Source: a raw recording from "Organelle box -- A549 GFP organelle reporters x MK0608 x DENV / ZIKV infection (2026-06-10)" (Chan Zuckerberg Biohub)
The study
Live human lung adenocarcinoma A549 cells carrying a GFP organelle marker and an mCherry virus reporter are filmed with or without dengue or Zika virus, and with the antiviral MK-0608 (blocks viral genome replication) or its solvent DMSO.

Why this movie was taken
It is one field of well 08, uninfected with DMSO, a control for the infected and drug-treated wells; nobody chose it for what it shows. Top left: GFP-TOMM20 (mitochondrial outer membrane), maximum projection that may not span the cells' whole depth. Top right: label-free phase, one plane. Bottom left: mCherry pAL40, a dengue infection sensor; from general knowledge, not the record, such sensors are anchored in the endoplasmic reticulum and move into the nucleus once cut by the viral protease. Bottom right: merge, GFP green, mCherry magenta. Spinning-disk confocal, 0.352 µm per pixel. Only four frames, at 0, 6, 12 and 18 h after the first, so cells can move, divide or detach unseen between them. Fluorescence is reduced in size, gamma 0.7, fixed contrast; bright parts can saturate. Bleaching, drift and focus are uncorrected.

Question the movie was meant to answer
Without virus or drug, how do the cells, their mitochondria and the sensor's distribution look over 18 h, and does anything change?

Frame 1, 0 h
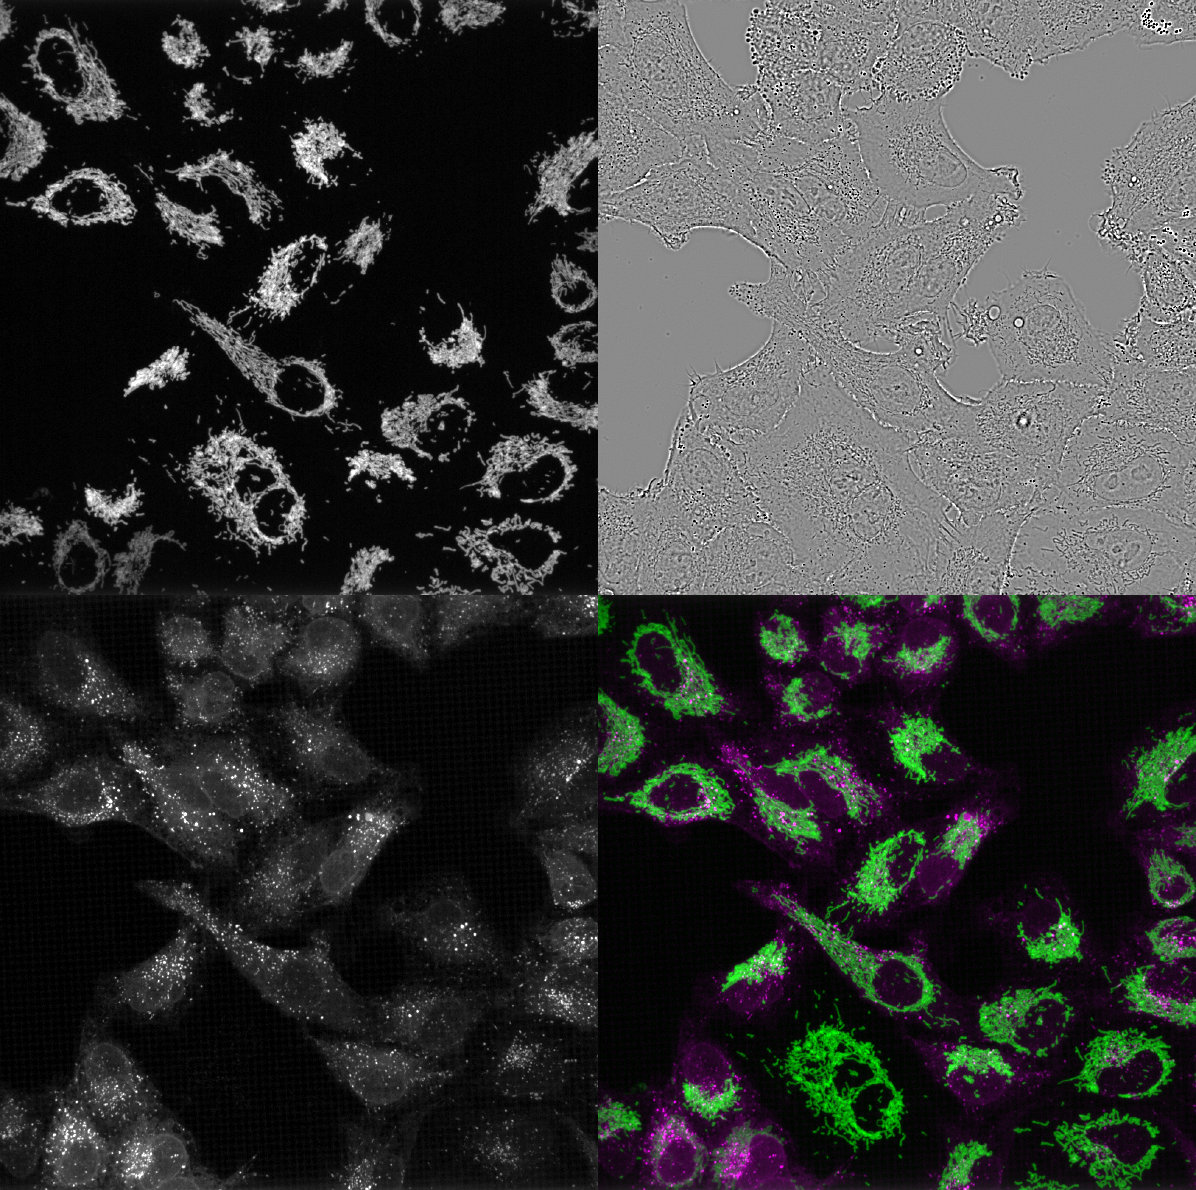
These A549 cells, an epithelial lung cancer line, carry two reporters that set the baseline for the infected wells. GFP-TOMM20 sits in the mitochondrial outer membrane and outlines a network that constantly fuses, divides and travels along microtubules. The mCherry sensor should stay anchored in the endoplasmic reticulum unless dengue protease cuts it and frees its reporter to enter the nucleus. With no virus here, the film asks how far growth, movement and solvent alone alter either pattern.

At the start the cells look healthy: they lie flat and joined in sheets, with free edges bordering open substrate where they could still spread or divide. Their mitochondria are mostly tubules massed around or to one side of the nucleus. In one elongated cell they run in parallel down a long extension, probably along microtubules. A large cell's network encloses two round spaces, suggesting two nuclei.

The sensor gives a diffuse cytoplasmic haze, with faint outlines around some nuclei, as expected for the endoplasmic reticulum, plus many bright puncta. These may be lysosomes, where mCherry resists degradation, but no marker tests that. Sensor level varies widely, and the large cell has almost none. Some nuclei look about as bright as their cytoplasm, so modest nuclear signal alone cannot indicate infection.

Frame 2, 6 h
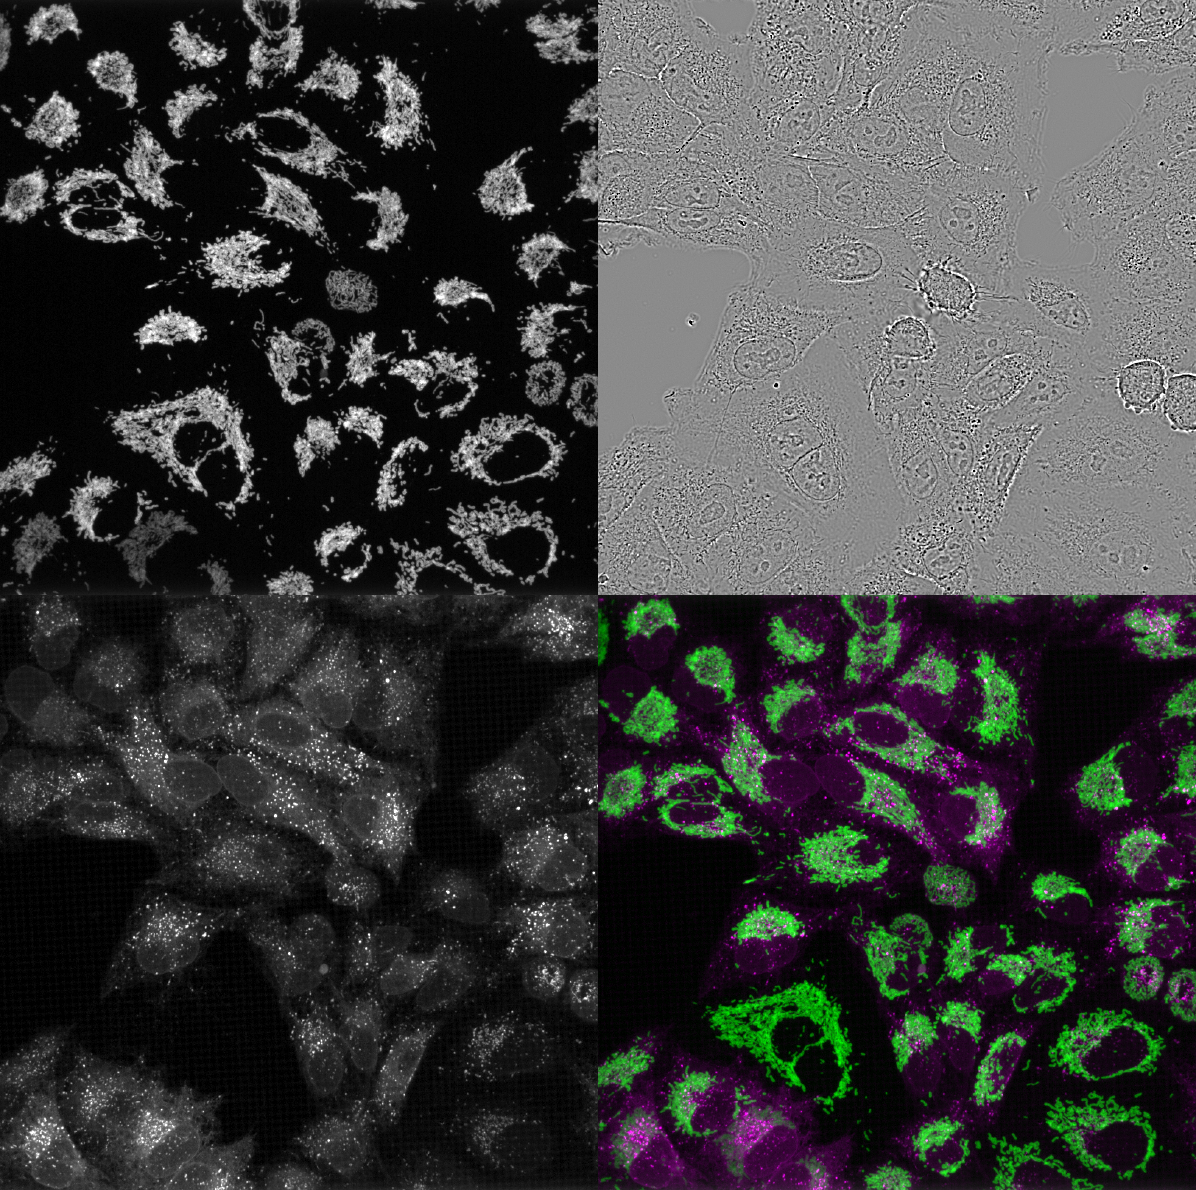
The cell layer is growing and closing its gaps, as healthy uninfected A549 cells should. Open substrate has fallen from about a fifth of the field to about a tenth, and more separate mitochondrial networks are in view, though migration could account for some of the extra cells.

Four cells have rounded up, two near the centre and two touching at one edge. This is probably mitosis. One central cell keeps thin retraction fibres to the substrate, and its short mitochondria are spread through the whole body instead of massed beside the nucleus. In the other three the mitochondria form a shell around a clearer centre, which a spindle or a nucleus could occupy. The touching pair may be new daughters, but no frame caught a split, and early detachment remains possible. The dimmer TOMM20 of these cells may only mean that the projection misses part of their height.

The large sensor-poor cell still has two nuclei, now clear in phase, which supports the earlier suggestion. Elsewhere the sensor remains diffuse and punctate. Most nuclei are dimmer than the thick cytoplasm beside them; some match it or exceed thinner cytoplasm, probably from envelope signal above and below, so modest nuclear signal occurs without virus.

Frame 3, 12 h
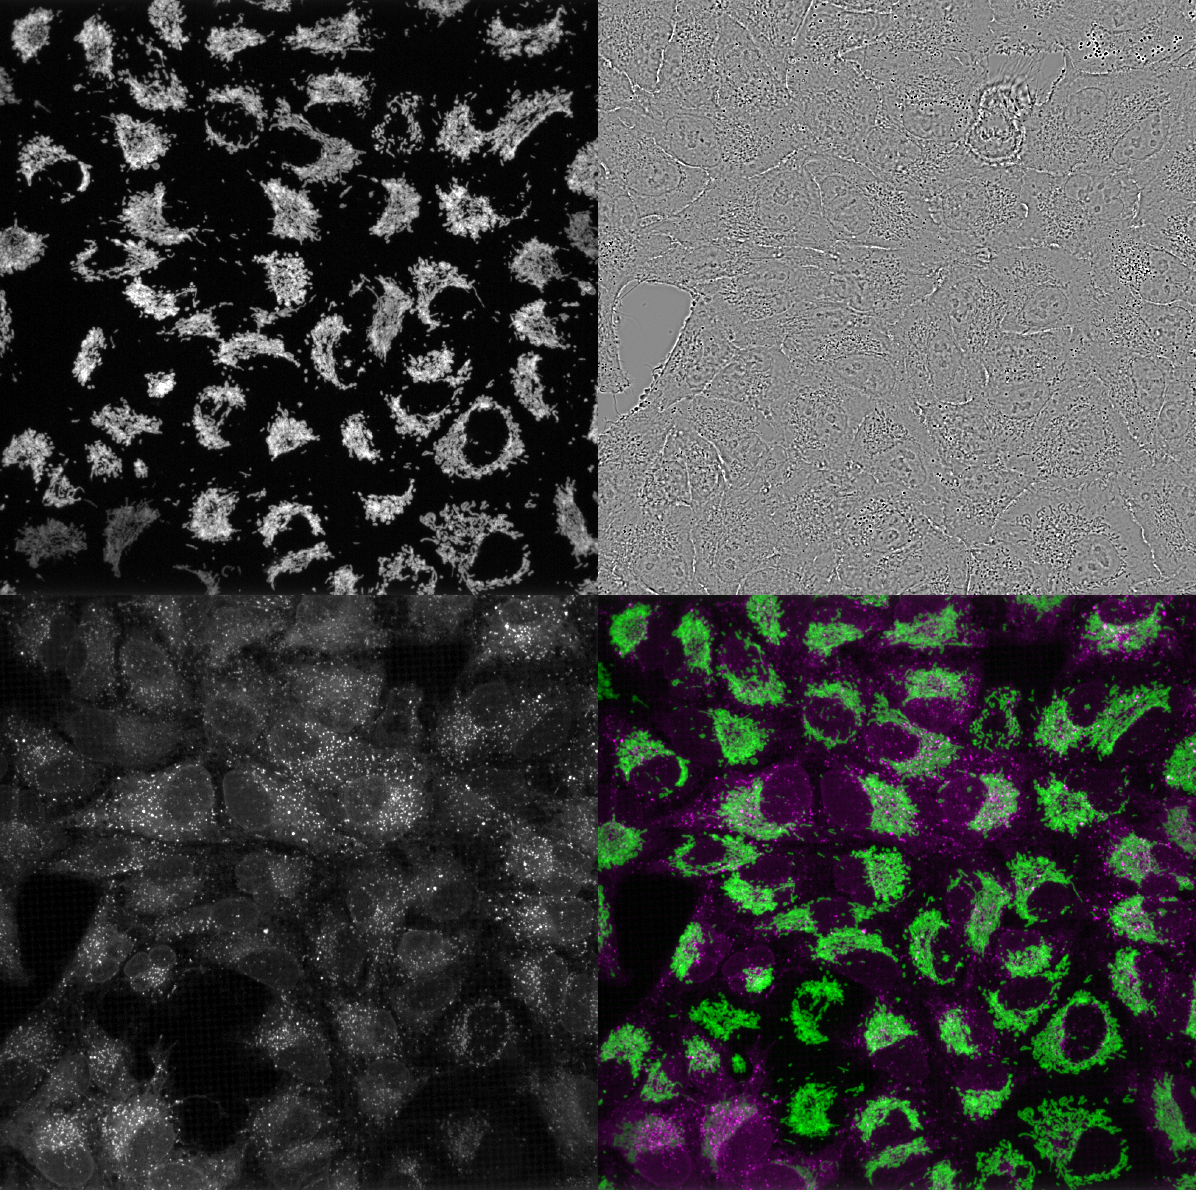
The cells have grown into a nearly confluent sheet: more mitochondrial networks fill the field, and only one gap of about a cell's size and a smaller one remain. None of the four cells rounded at 6 h is still round, and flat cells occupy their sites. That favours mitosis over death, though detached cells could have floated away.

The large binucleate cell is no longer recognisable. Where it lay, three smaller networks and a fragment now sit in cytoplasm with no detectable sensor. No other cell nearby lacked sensor so completely at 6 h, so it probably divided, passing on that lack. Three products would suggest a multipolar division, a risk when a cell has extra centrosomes, although cells with working p53 mostly cluster them and still divide in two (PMC3208627). No frame caught the division.

One new cell has rounded beside the small gap. Fine parallel retraction fibres cross that gap, so the cell probably bared part of it by pulling in. Short mitochondria surround a clear centre containing a dark granular band about 10 µm long, perhaps a chromosome plate, which favours division over death without proving it. Other mitochondria look modestly shorter and grainier, perhaps from crowding, mild light stress or a focus change. The sensor still shows no clear shift into nuclei.

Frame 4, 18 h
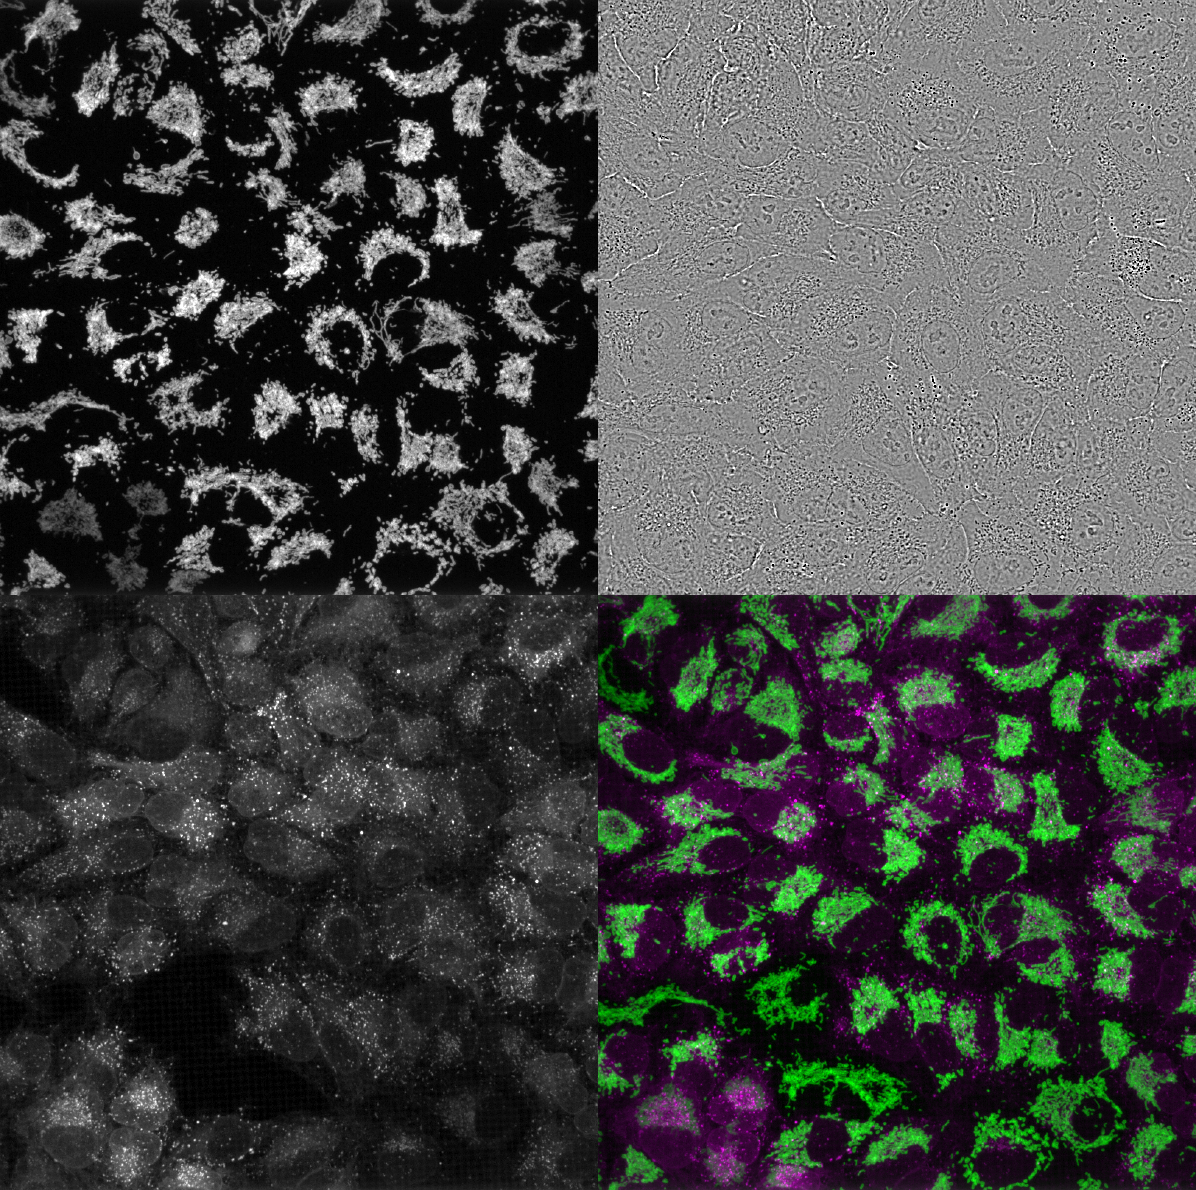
The uninfected cells have completed their sheet: flat cells now cover both remaining gaps. Spreading and division probably both contributed. No fully rounded cell remains, but two small compact cells with raised edges lie side by side in the upper part of the sheet, one with sparse, short mitochondria; they are probably daughters still respreading. Flat cells occupy the site of the cell rounded at 12 h, but its fate went unseen.

Reporter levels still vary in patches. In the corner group with high sensor and dim TOMM20, two compact neighbours now lie where one network lay at 12 h. Each has about half its mitochondrial area and the same dim TOMM20, and their nuclei face each other, so that cell very probably divided and both daughters kept its expression levels. Three networks without detectable sensor still lie in and beside the sensor-poor patch, one arching over what may be two nuclei. Their persistence fits a division of the binucleate cell into three or so, but does not show one.

Many mitochondria remain short and grainy, yet one cell sends long, thin tubules around its nucleus, so the network has not collapsed everywhere. The sensor stays diffuse and punctate, without a sheet-wide nuclear shift. Over 18 h, then, growth and crowding changed the sheet most; shorter mitochondria alone would be weak evidence of infection.

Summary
A549 cells are epithelial: they spread over free substrate, divide and join neighbours until a closed sheet forms. TOMM20 marks their mitochondria, which fuse, divide and move along microtubules, while the sensor should stay in the endoplasmic reticulum unless dengue protease cuts it.

At 0 h the cells lay flat in patches, leaving about a fifth of the field bare, and most mitochondria were tubules massed beside or around the nucleus. By 6 h the bare area had about halved and four cells had rounded up, probably for mitosis, with short mitochondria spread through one and arranged around a clearer centre in the others. By 12 h flat cells occupied those sites, more networks filled the field and two small gaps remained; one new cell had rounded, pulling out retraction fibres. By 18 h the sheet was closed, with two pairs of small compact cells that were probably recent daughters. Growth and spreading probably both contributed, along with migration.

Mitochondria became modestly shorter and grainier, though some long tubules persisted at 18 h. The sensor stayed diffuse and punctate, and its level varied between cells throughout.

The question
The movie answers partly. Without virus or drug, the cells stayed attached and spread, with no obvious widespread death, and progressed from open patches (0 h) to a closed sheet (18 h). Their mitochondria changed little: isolated ones had a median length of about 3.2 µm at 0 h and 2.7 µm at 18 h. Two other fields of this well, crowded from the start, ranged from 2.9 to 3.3 µm without a consistent fall like this one, so neither crowding, light nor DMSO is established as the cause. The sensor showed no sheet-wide move into nuclei in any of the four frames, although a few nuclei matched their cytoplasm; in a dengue-infected DMSO field of the same experiment, by contrast, it filled many nuclei by 6 h and most by 12 h. One field at six-hour intervals cannot give division or death rates, follow individual cells reliably, or separate DMSO's effect from time in culture.

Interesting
1. A large binucleate cell without detectable sensor (0 and 6 h) was replaced by three sensor-free networks at 12 h, and three were still there at 18 h, one perhaps binucleate. It may have divided into more than two cells, but migration from outside the field cannot be excluded. I am moderately sure it divided, less sure into how many. Imaging every 5–10 minutes with DNA and centrosome markers would test this.

2. A corner group kept high sensor and TOMM20 at about half the usual level in all frames, and between 12 and 18 h one of its networks was replaced by two of half the area with the same levels. Daughters probably inherit expression levels, and the two reporters may be controlled separately. I am fairly confident of that division, less sure of kinship across the whole group. Lineage tracking, or sorting and regrowing such cells, would test it.

3. Sensor puncta persisted in all frames, often clustered beside the nucleus. They could be lysosomes holding mCherry that resists degradation, or sensor aggregates. I am confident of the puncta, but their identity is a guess. LysoTracker or LAMP1 colocalization would test it, with an endoplasmic reticulum marker and a lysosomal protease inhibitor to see whether the sensor is delivered there and degraded.

